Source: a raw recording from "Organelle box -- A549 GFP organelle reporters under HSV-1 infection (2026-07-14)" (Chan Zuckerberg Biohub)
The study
Live human lung adenocarcinoma cells (A549), each well carrying one GFP-tagged organelle marker, are left uninfected or given mCherry-tagged herpes simplex virus 1 (HSV-1) at MOI 3 and imaged on a spinning-disk confocal.

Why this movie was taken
It is one field of many (32 infected fields in wells C5 and D5, 18 uninfected in A5 and B5 for this marker), collected to follow organelles with and without infection; it was not chosen for what it shows. This field is infected, well C5. Top left: GFP-tagged PNPLA2, a lipid droplet marker, as a maximum projection that may not span the whole cell depth. Top right: label-free phase, one plane. Bottom left: the virus's mCherry, which fills infected cells, one plane. Bottom right: Hoechst (DNA), one plane. Six frames, at 0, 3, 6, 9, 12 and 15 h after virus was added; 0.351 µm per pixel. Cells can move, divide or detach unseen between frames. Fluorescence is shown at fixed contrast with gamma 0.7, and the brightest parts can saturate; bleaching, drift and focus are not corrected.

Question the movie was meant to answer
Do the PNPLA2-GFP signal, viral mCherry, nuclei and cell shape change over 15 h after virus is added, and if so when and in which cells?

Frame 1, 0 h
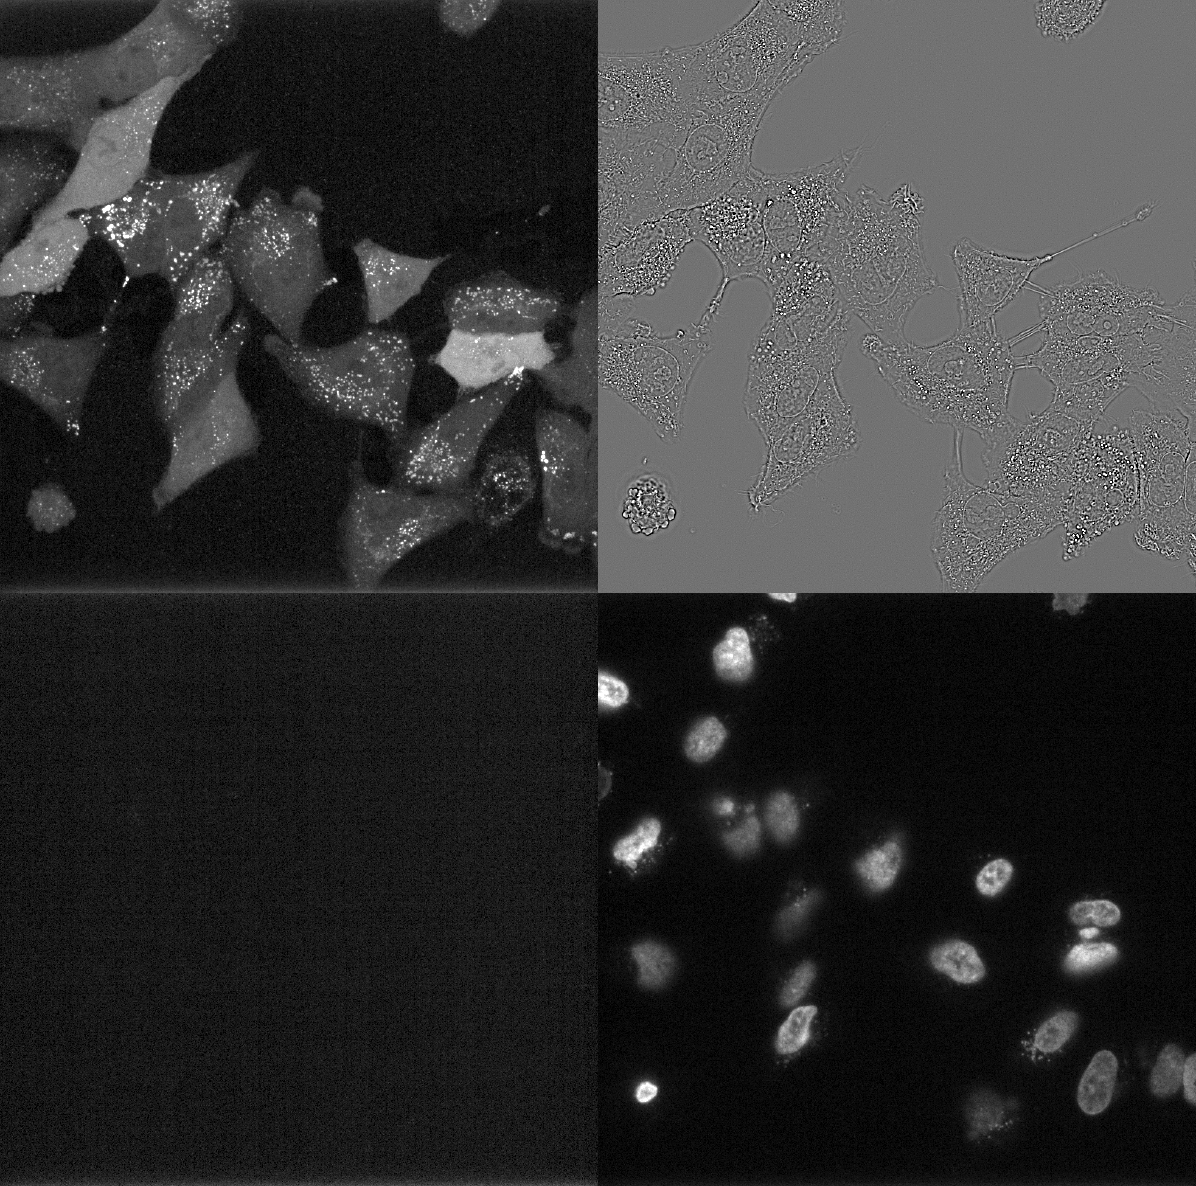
These A549 lung carcinoma cells store neutral lipid in droplets, and PNPLA2 (ATGL) is the lipase that begins releasing it, cutting triglyceride to diacylglycerol and a fatty acid. In other cells, PNPLA2 moves between droplet surfaces and membrane or soluble pools, with ABHD5 activating it and G0S2 restraining it. GFP therefore reports where the lipase sits, not how active it is or how much fat is stored. HSV-1 delivers its DNA to the nucleus, where it is transcribed and replicated; the mCherry should mark cells once viral expression is under way. The experiment asks whether infection then alters the lipase, nuclei or cell shape.

At 0 h, no cell has detectable mCherry, as expected before viral genes have had time to act, so this is the baseline. Most cells are flat and attached, some linked by thin processes, with intact oval or indented nuclei. PNPLA2 lies in puncta, probably droplets, often clustered beside the nucleus, over a diffuse pool. The balance varies: some cells are crowded with puncta, while a few are bright and mostly diffuse, probably reflecting unequal expression or lipid load. One isolated cell is already rounded and blebbed with a small, compact nucleus, too early for infection to be a likely cause. It could be stressed or dying, or poorly attached or recently divided; one time point cannot tell.

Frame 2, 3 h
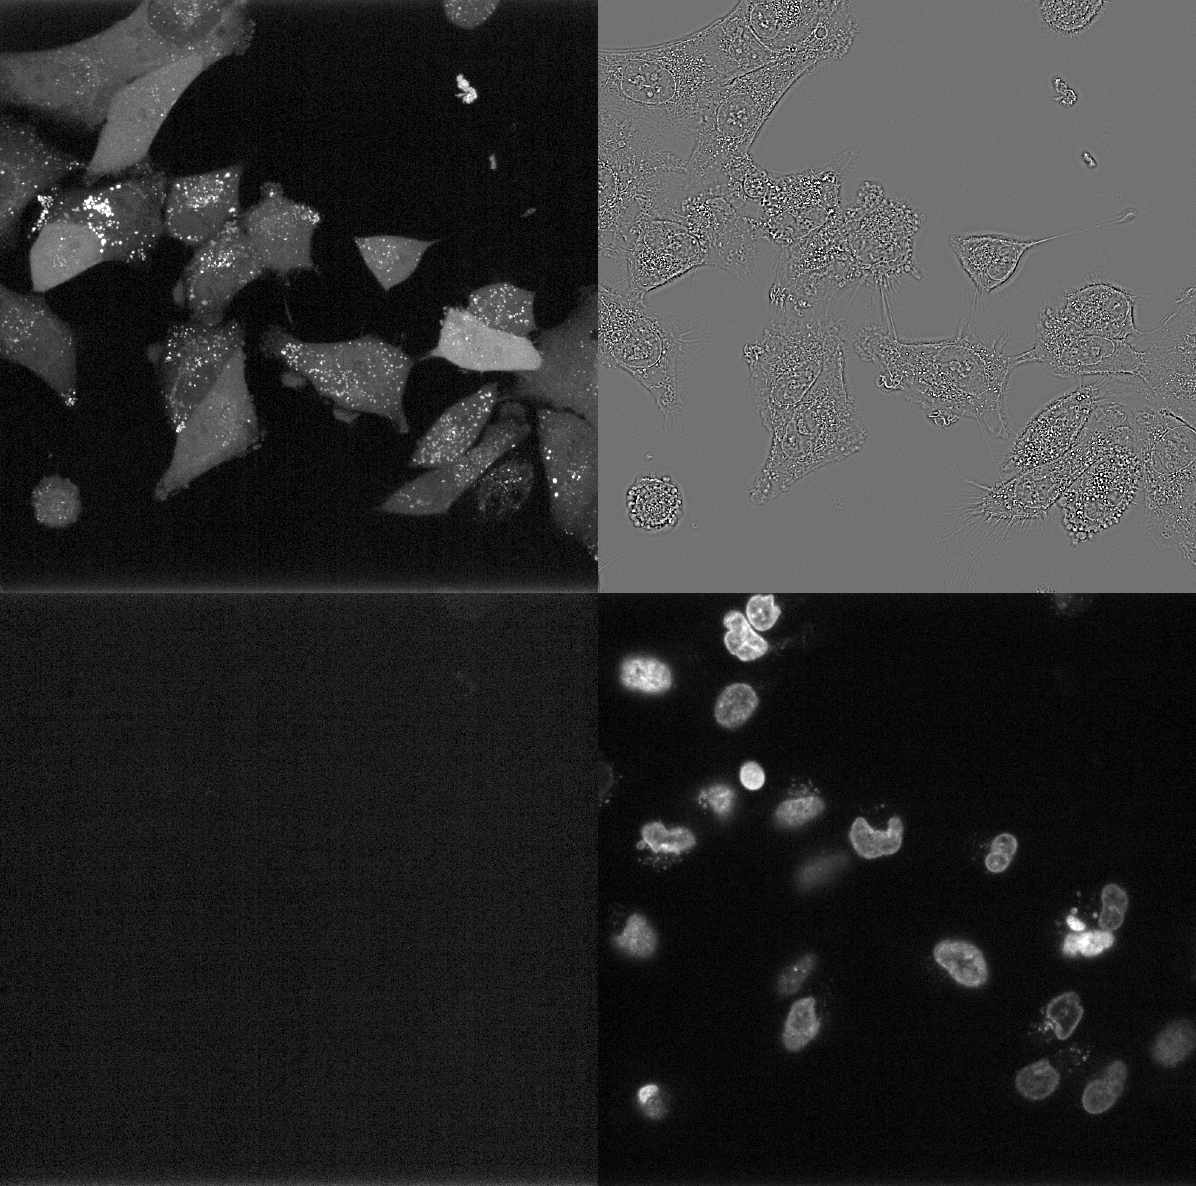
Viral expression is only just reaching detection: the rounded cell at the upper edge has mCherry slightly above background, and every other cell is still dark. In Vero cells, foci of the viral regulator ICP4 are present by 2 h and merge into larger replication compartments at about 4 h (PMC6832731), so dark cells here may well be infected but hold too little tagged protein to see.

The cells are remodelling their adhesions. Several have drawn in their edges or shifted, leaving fine retraction fibres, as between the central cells and along the lower right cluster. Ordinary migration could explain this. Some nuclei are more deeply folded, including one now horseshoe-shaped, and a few show a sharper DNA rim. That could be early chromatin displacement, but a changed focal plane or cell contraction is as likely. The isolated blebbed cell's nucleus appears about 40% larger and dimmer, so it is probably loosening rather than shrinking as in a dying cell. A compact, evenly bright DNA body beside the puncta-rich cell is probably a pyknotic nucleus.

PNPLA2 remains on puncta in most cells. The small triangular cell now has fewer distinct puncta over its diffuse pool, and its nucleus has become two-lobed, so lipase may have left droplets or droplets shrunk there. Without virus signal in these cells, neither change can be assigned to infection.

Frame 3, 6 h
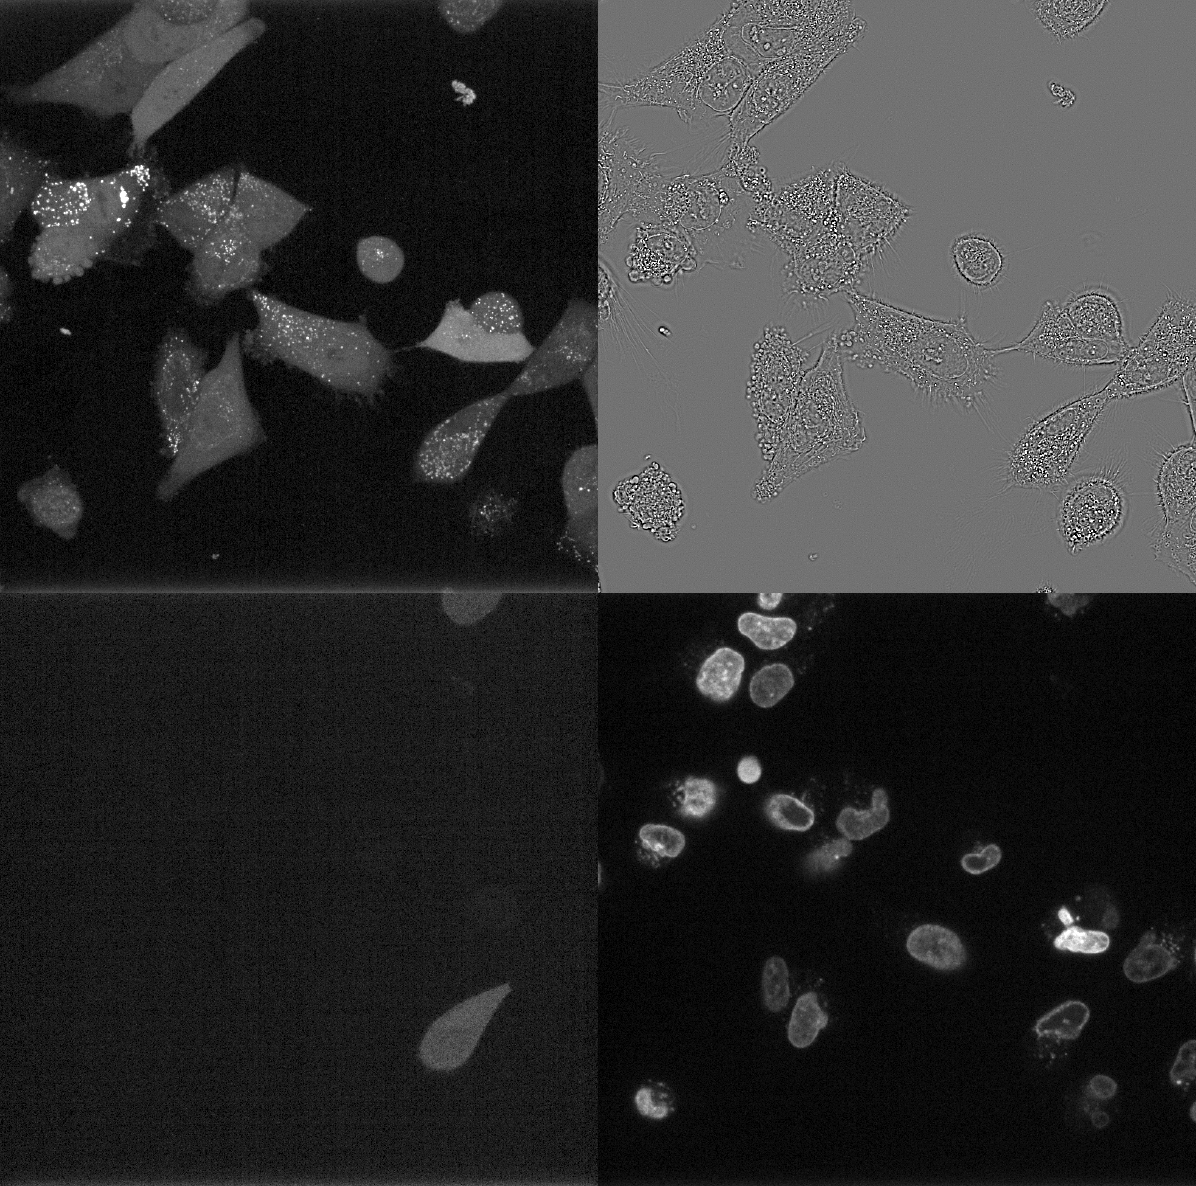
Viral expression is now unmistakable in two cells: mCherry fills the teardrop-shaped cell at lower right and has risen strongly in the rounded cell at the upper edge. It is barely above background in the rounded cell beside the bright, diffuse PNPLA2 cell and in the triangular cell. This unevenness probably reflects differing viral dose and pace of infection; in Vero cells infected with an mCherry-encoding HSV-1, onset also differed by more than 3 h between cells (PMC5671993). Dark cells may still be infected.

The teardrop cell appears to be the spindle cell whose DNA rim was already sharp at 3 h. Its nucleus is still rimmed with a dim interior, which fits viral replication compartments pushing host chromatin outward and strengthens that earlier possibility. One central-cluster cell has the same rim without detectable mCherry. PNPLA2 remains on many puncta in the teardrop cell, so detectable viral expression has not stripped the lipase from its probable droplets.

Cells across the field are also losing adhesion. The triangular cell has withdrawn its process and rounded, with a rimmed, indented nucleus and mostly diffuse PNPLA2, while a still-dark cell in the left cluster now blebs. A flat cell near the left edge has gone, leaving retraction fibres, and the group around the teardrop cell has thinned; these cells crawled away or detached. Early infection could explain much of this, as could stress or ordinary contraction.

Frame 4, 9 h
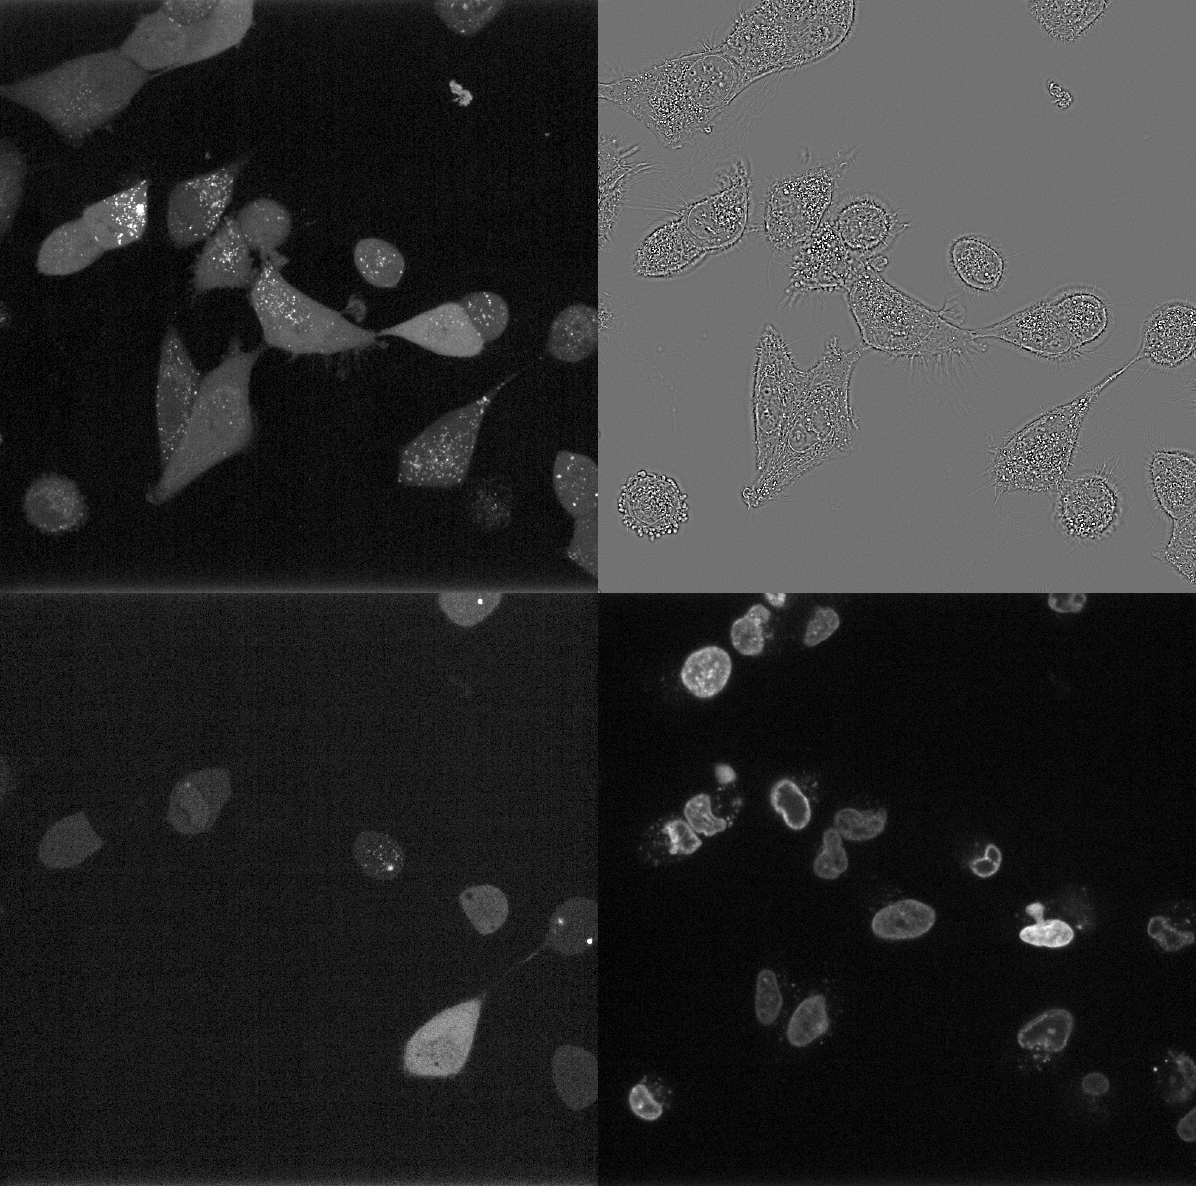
Viral expression now spreads through much of the field while infected cells contract. The teardrop cell's mCherry has risen strongly, and signal is clear in the rounded triangular cell, the cell beside the bright PNPLA2 cell, one cell in each of the left and central clusters, and rounded cells at the right edge, with a weaker signal in a cell at the left edge. At 9 h this more likely reflects slower or lower-dose first-round infections catching up than spread from neighbours.

The central cell had a rimmed nucleus at 6 h with no detectable mCherry, and the triangular cell's rim was clear when its mCherry was barely visible. Nuclear reorganisation thus probably began near or below the detection limit, consistent with growing replication compartments. In the central cell, mCherry is about 1.4 times stronger over the nucleus than beside it. The left cell that blebbed is now smooth, rounded and mCherry-positive, so that blebbing was not terminal. Several mCherry-negative cells have contracted too, but the long central cell and the pair below it remain spread with oval nuclei.

PNPLA2 puncta persist in infected cells. In the triangular cell they look more distinct than at 6 h but are no more numerous, about half as many as at 0 h, so its earlier reduction has not clearly reversed. mCherry foci there could be viral assemblies or degradative compartments.

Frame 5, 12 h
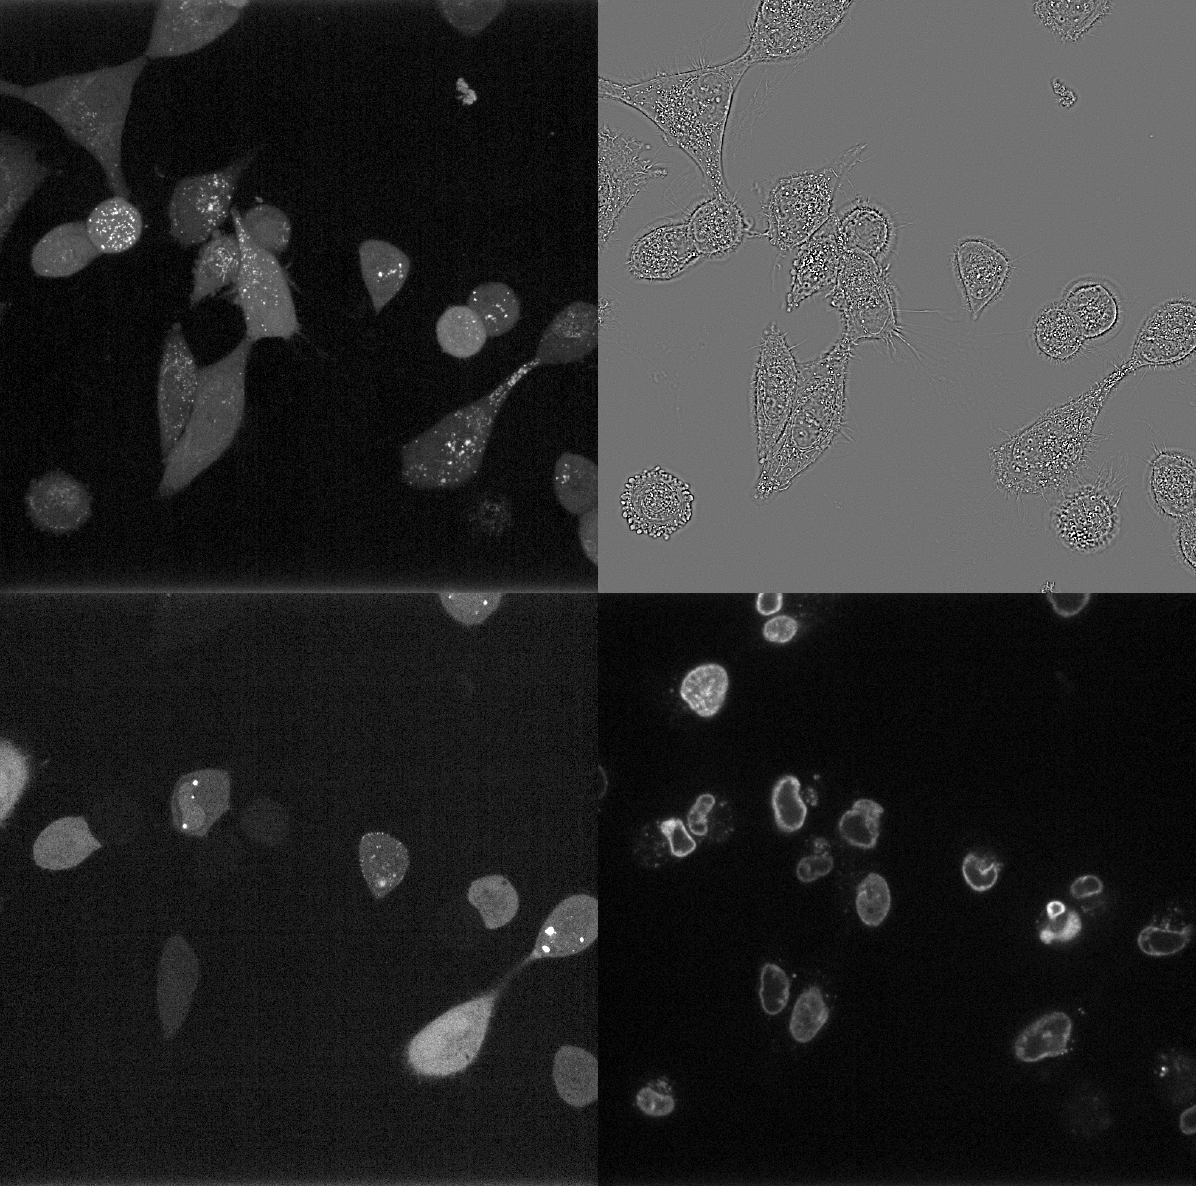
Viral expression is advancing at different rates in different cells. mCherry has risen in the left-cluster cell and strongly at the left edge, and is newly detectable in the slender cell of the lower pair. It is weak in a rounded central-cluster cell and barely above background in four more: the puncta-rich left-cluster cell, a second small central-cluster cell, the bright PNPLA2 cell and a cell at the top edge. The slender cell's nucleus, oval and evenly stained at 9 h, now has a DNA rim and dim interior, as expected if replication compartments are growing. The puncta-rich cell's nucleus is now clearly rimmed as well. Slow first-round infection or spread from neighbours could explain these late cells.

Brighter mCherry foci in the right-edge and central cells could be viral assembly sites or degradative compartments. PNPLA2 puncta persist but are fewer in the teardrop and triangular cells, and those left look clustered or, in the triangular cell, somewhat coarser. Droplets may have clustered or fused, or small ones may have lost lipase or faded below detection. Puncta also line the teardrop's thickened process.

Shape does not track mCherry simply: the triangular cell has re-formed a point, while the mCherry-negative long central cell and the barely positive bright PNPLA2 cell have contracted. The latter's nucleus, bright in every frame so far, is now lobed, which could reflect stress or early infection. The upper-left cell stays spread, without a rimmed nucleus.

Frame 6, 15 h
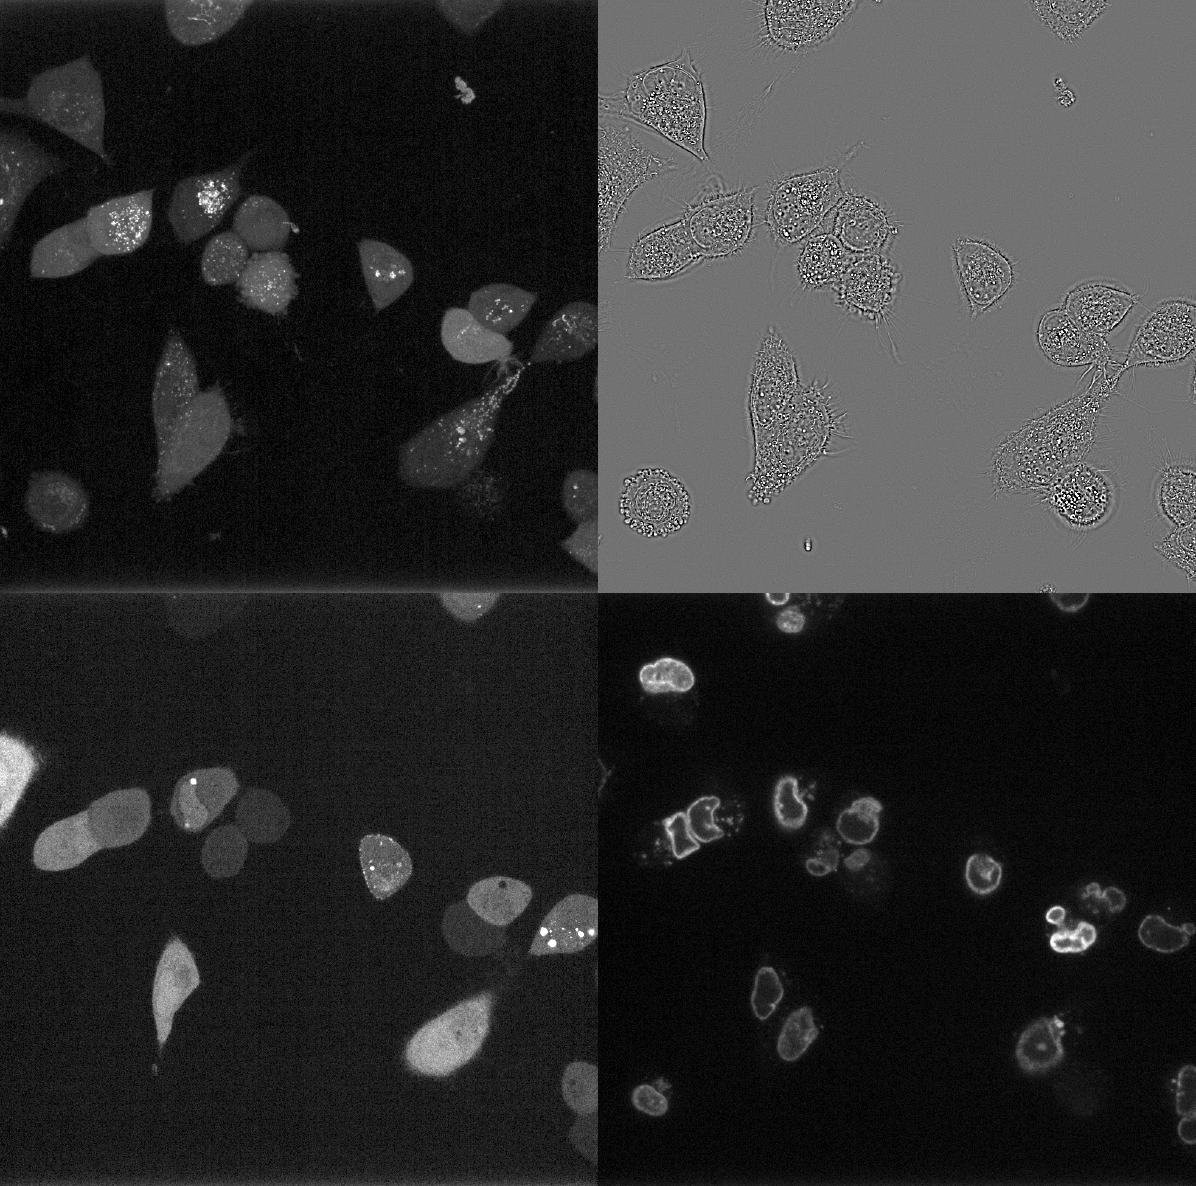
More cells now accumulate viral protein, while cells infected earlier remain in place. mCherry has risen sharply in the slender cell and in the puncta-rich left-cluster cell, and clearly in two central-cluster cells and the bright PNPLA2 cell, all but the slender cell only weakly positive at 12 h. It is new in a cell at the lower right edge. The bright PNPLA2 cell's lobed nucleus now has distinct DNA rims, which favours infection over stress alone. Late first-round infection or spread could explain these cells.

The upper-left cell has withdrawn its processes, and its nucleus is now indented and rimmed without mCherry, possibly early infection. The long central cell has rounded with a ragged surface, still mCherry-negative. Conversely, the puncta-rich and bright PNPLA2 cells have elongated from rounded shapes, so contraction does not require visible viral protein and is not irreversible. The blebbed cell that was already rounded at 0 h is still here, mCherry-negative, with a larger, evenly stained nucleus.

PNPLA2 persists on puncta, now massed tightly in one infected central-cluster cell and strung into lines in the right-edge cell. Droplet transport or clustering is likely, but changes in lipolysis cannot be inferred.

